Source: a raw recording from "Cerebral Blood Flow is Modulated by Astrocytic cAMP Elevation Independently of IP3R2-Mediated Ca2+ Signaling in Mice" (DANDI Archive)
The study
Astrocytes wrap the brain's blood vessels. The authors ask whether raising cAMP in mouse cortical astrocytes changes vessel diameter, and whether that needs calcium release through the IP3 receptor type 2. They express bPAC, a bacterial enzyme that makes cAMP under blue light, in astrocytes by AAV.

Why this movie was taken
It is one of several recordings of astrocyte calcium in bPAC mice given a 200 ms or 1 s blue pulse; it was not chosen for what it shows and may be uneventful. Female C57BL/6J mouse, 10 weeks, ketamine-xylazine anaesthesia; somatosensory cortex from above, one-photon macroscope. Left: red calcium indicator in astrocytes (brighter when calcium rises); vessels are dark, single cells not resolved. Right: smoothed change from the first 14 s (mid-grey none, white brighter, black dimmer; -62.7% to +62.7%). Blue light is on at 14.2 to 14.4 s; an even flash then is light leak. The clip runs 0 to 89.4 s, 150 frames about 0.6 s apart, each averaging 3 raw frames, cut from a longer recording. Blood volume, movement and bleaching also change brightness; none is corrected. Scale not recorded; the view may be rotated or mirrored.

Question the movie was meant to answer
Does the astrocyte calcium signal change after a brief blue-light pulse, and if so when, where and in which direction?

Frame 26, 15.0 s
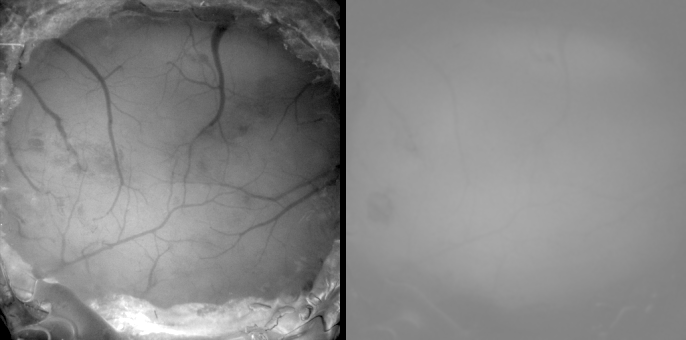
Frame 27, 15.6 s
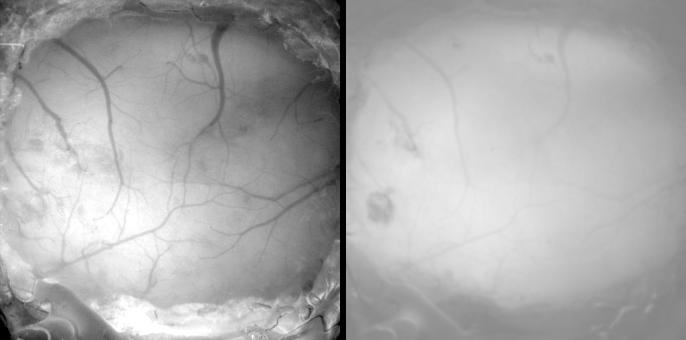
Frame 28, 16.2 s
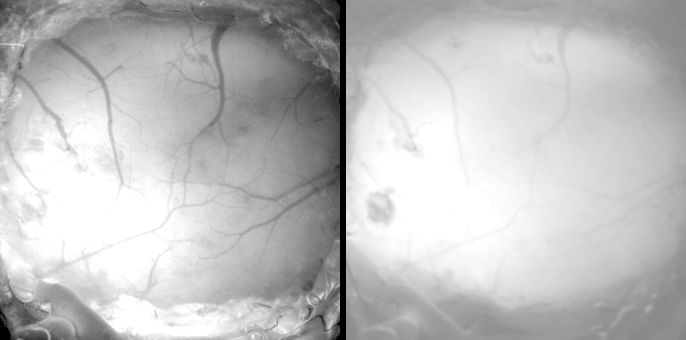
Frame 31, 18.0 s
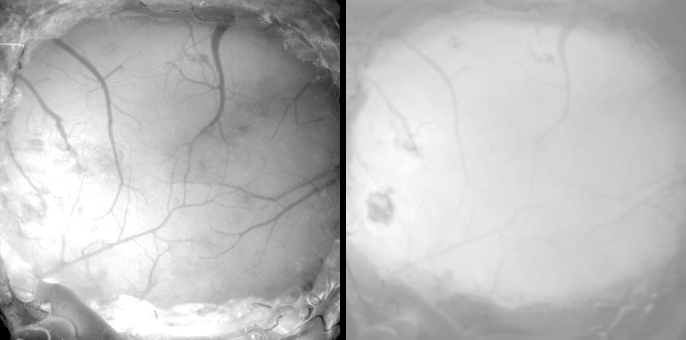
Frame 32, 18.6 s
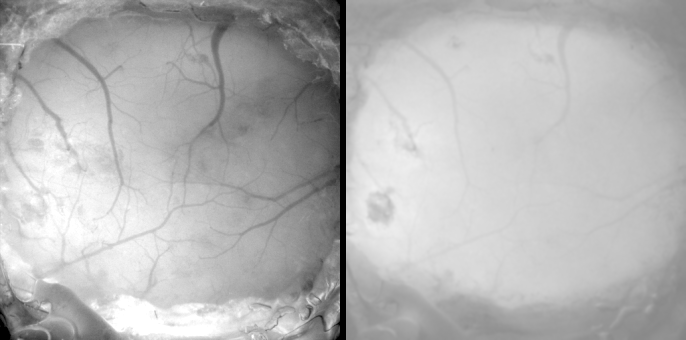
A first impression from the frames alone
Astrocyte calcium rises within a second of the bPAC pulse and then shuts itself down within seconds. Seen: per the notes, central cortex is about 16% above baseline at 15.0 s, 40% at 15.6 s and about 54% at 16.8 s, then falls by roughly an eighth of what remains per 0.6 s, with no second peak. The steepest gain comes more than a second after the light is off. Known: bPAC usually makes cAMP for many seconds after light. Inference: calcium follows the onset of cAMP rather than its level, through IP3 receptor inactivation, store depletion or desensitisation. Alternatively, the trigger is not astrocyte cAMP at all but light-evoked arousal or a neuronal volley. The missing calcium plateau during probable cAMP elevation is the puzzle.

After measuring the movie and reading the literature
Brief light-triggered astrocyte calcium surge mostly fades within seconds
In all six recordings examined, a brief blue flash meant to raise cAMP in astrocytes was followed by a calcium-signal surge that peaked about 2 to 4.5 seconds after the light came on and lost three quarters or more of its height within ten seconds, leaving a weaker tail whose cause is not settled; whether cAMP caused the surge was not tested.

What is untested comes first. These movies show calcium brightness only. cAMP was not measured, and no bPAC-free, IP3R2-knockout or unstimulated movie was available, so the cause of the surge and the reason for its fall are inferences.

What is seen is solid. After a 200 ms blue pulse the astrocyte signal rose over the whole exposed cortex: 16% at 15.0 s, 42% at 15.6 s and 55% at 16.8 s, with its largest step about one second after light-off. It then lost about an eighth of its value per frame for some six seconds. A rise and a mostly-fast fall occurred in 6 of 6 movies, with 74-85% of the peak lost in ten seconds. One movie, rec_16130118, started about a second later. In two of six, a dip separates the light leak from the response, and blue-light photoswitching of R-GECO1 is too short-lived to explain a two-second climb (PMC3586699). The image does not move and two large vessels keep their width. Three-frame averaging blurs the onset but cannot make a decay of seconds.

'Shuts itself off' is too strong. In the main movie a fifth of the peak remains ten seconds later, and baseline is reached only near 53 s. The decay slows in 6 of 6 movies, but fourfold or more in only 4 of 6; rec_16130118 has little tail. The tail is not proven to be calcium: its map resembles the peak, but it overlaps uncorrected drift, the brightest places end dimmest, and stray light reaches even bone.

The puzzle also leans on an assumption about cAMP. In bPAC neurons a cAMP-gated current peaked 1.2 s after a 50 ms flash and halved about 10 s later (PMC8522238). If astrocytes are similar, cAMP is already falling while calcium falls. The 1 s pulses did not clearly lengthen the transient, which fits one-shot release or a saturated enzyme.

The nearest known result is PMC4169180: in cultured astrocytes, light-driven Gs signalling raises calcium through adenylyl cyclase, phospholipase C and released ATP. In vivo, brief calcium with longer cAMP is known for noradrenaline (PMC6981284). What is left is a time course in living cortex, which the source paper may already plot; it could not be found or read, and only its title and record were seen. I score this as an expected response of a known kind.

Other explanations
1) Light leak or photoswitching of the red indicator as main cause: about 3%. R-GECO1 photoactivation decays with half-lives 0.56-0.94 s (PMC3586699); here brightness climbs for about 2.4 s. In 2 of 6 movies (rec_16130118, rec_16130041) a dip separates leak from response; in the other 4 they cannot be separated, and rec_16130125 has no stored or clear pulse. The indicator is unnamed, so a small early contribution is open.
2) Light alone, arousal or neurons rather than astrocyte cAMP: about 20%. Against: PMC5290324; ketamine-xylazine makes arousal less likely (inference). For: bPAC in hippocampal cells raised neuronal activity (PMC8760681), so leaky neuronal expression, or neurons driven by the astrocytes, would fit.
The next three concern the decay and are not exclusive of the above.
3) Blood volume or bleaching shapes the slow part: likely to some degree (about 50%). For: uncorrected drift in 5 of 6 baselines, late undershoot of 7%, peak/end anticorrelation. Against it making the main fall: 55 to about 11%, vessel widths steady within about 2.5%. Only two large vessels were measured; small-vessel changes would be missed.
4) Calcium limits itself while cAMP stays high (first reader): about 25%; needs a cAMP sensor.
5) Indicator off-kinetics set the fall: cannot be judged, indicator unnamed.

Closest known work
NEAREST: PMC4169180 (opened). Cultured astrocytes: light-driven Gs signalling raises calcium through adenylyl cyclase, PLC and released ATP. Same: light to cAMP pathway to calcium. Differs: culture, receptor not bPAC. Left as new here: only that a similar surge follows bPAC light in living cortex, with its time course; the source paper may well already show that.
PMC6981284 (opened): in vivo astrocyte calcium answers the initial noradrenaline rise and ends before cAMP does; store exhaustion proposed. Same idea of brief calcium with longer cAMP; differs: alpha1-driven calcium.
PMC10487464 (opened): Opto-alpha1 (Gq), same cortex, about 30 s calcium elevation; differs: Gq, not cAMP.
PMC8522238 (opened): bPAC cAMP-gated current kinetics in neurons; no astrocyte calcium in passages read.
PMC12554215 (opened): red-light cyclase in cortical astrocytes, blood flow and IP3R2-independent potentiation; no calcium time course in passages read.
PMC8760681 (opened): bPAC raises hippocampal neuronal activity.
PMC5290324 (opened): light alone dilates vessels without astrocyte calcium.
PMC3586699 (opened): R-GECO1 photoactivation.
PMC13355343 (opened): calcium drives cAMP, the reverse direction.
PMC13360413 (opened): cAMP sensor tool in cell lines.

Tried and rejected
Leak or photoswitching as main cause: rejected on timing, with direct leak/response separation in 2 of 6 movies. Movement: at most 0.05 px. Large-vessel dilation: no clear width change, two vessels, few-percent changes would be missed. Slow spreading: main half-rise spread 0.13 s; faster spread is below the 0.6 s frame; half-rise in rec_16130049 is leak-contaminated and unused. Full shut-off: narrowed after a check. My own 'two-speed decay in five of six' was also narrowed: slowing in 6 of 6, strong in 4 of 6, slow time constant not identifiable. Extrapolated drift correction cannot separate bleaching from calcium; forcing the end of the clip to zero enlarges the tail but lowers its apparent independence from drift. 200 ms against 1 s amplitude in the same animal (55 and 31%) not interpreted: one recording each. A check failed on a print format and was rerun as a check.
PROCESSING: each frame averages three raw frames (0.6 s), which blurs onset and could hide a fast wave but cannot create a decay lasting seconds. Display clipping flattens peaks; checked with unclipped pixels. The right panel is smoothed, and stray light is shared, so agreement between nearby pixels is weak evidence for synchrony or a shared tail. The clip ends at 89.4 s of a longer recording, so the final baseline is unknown.

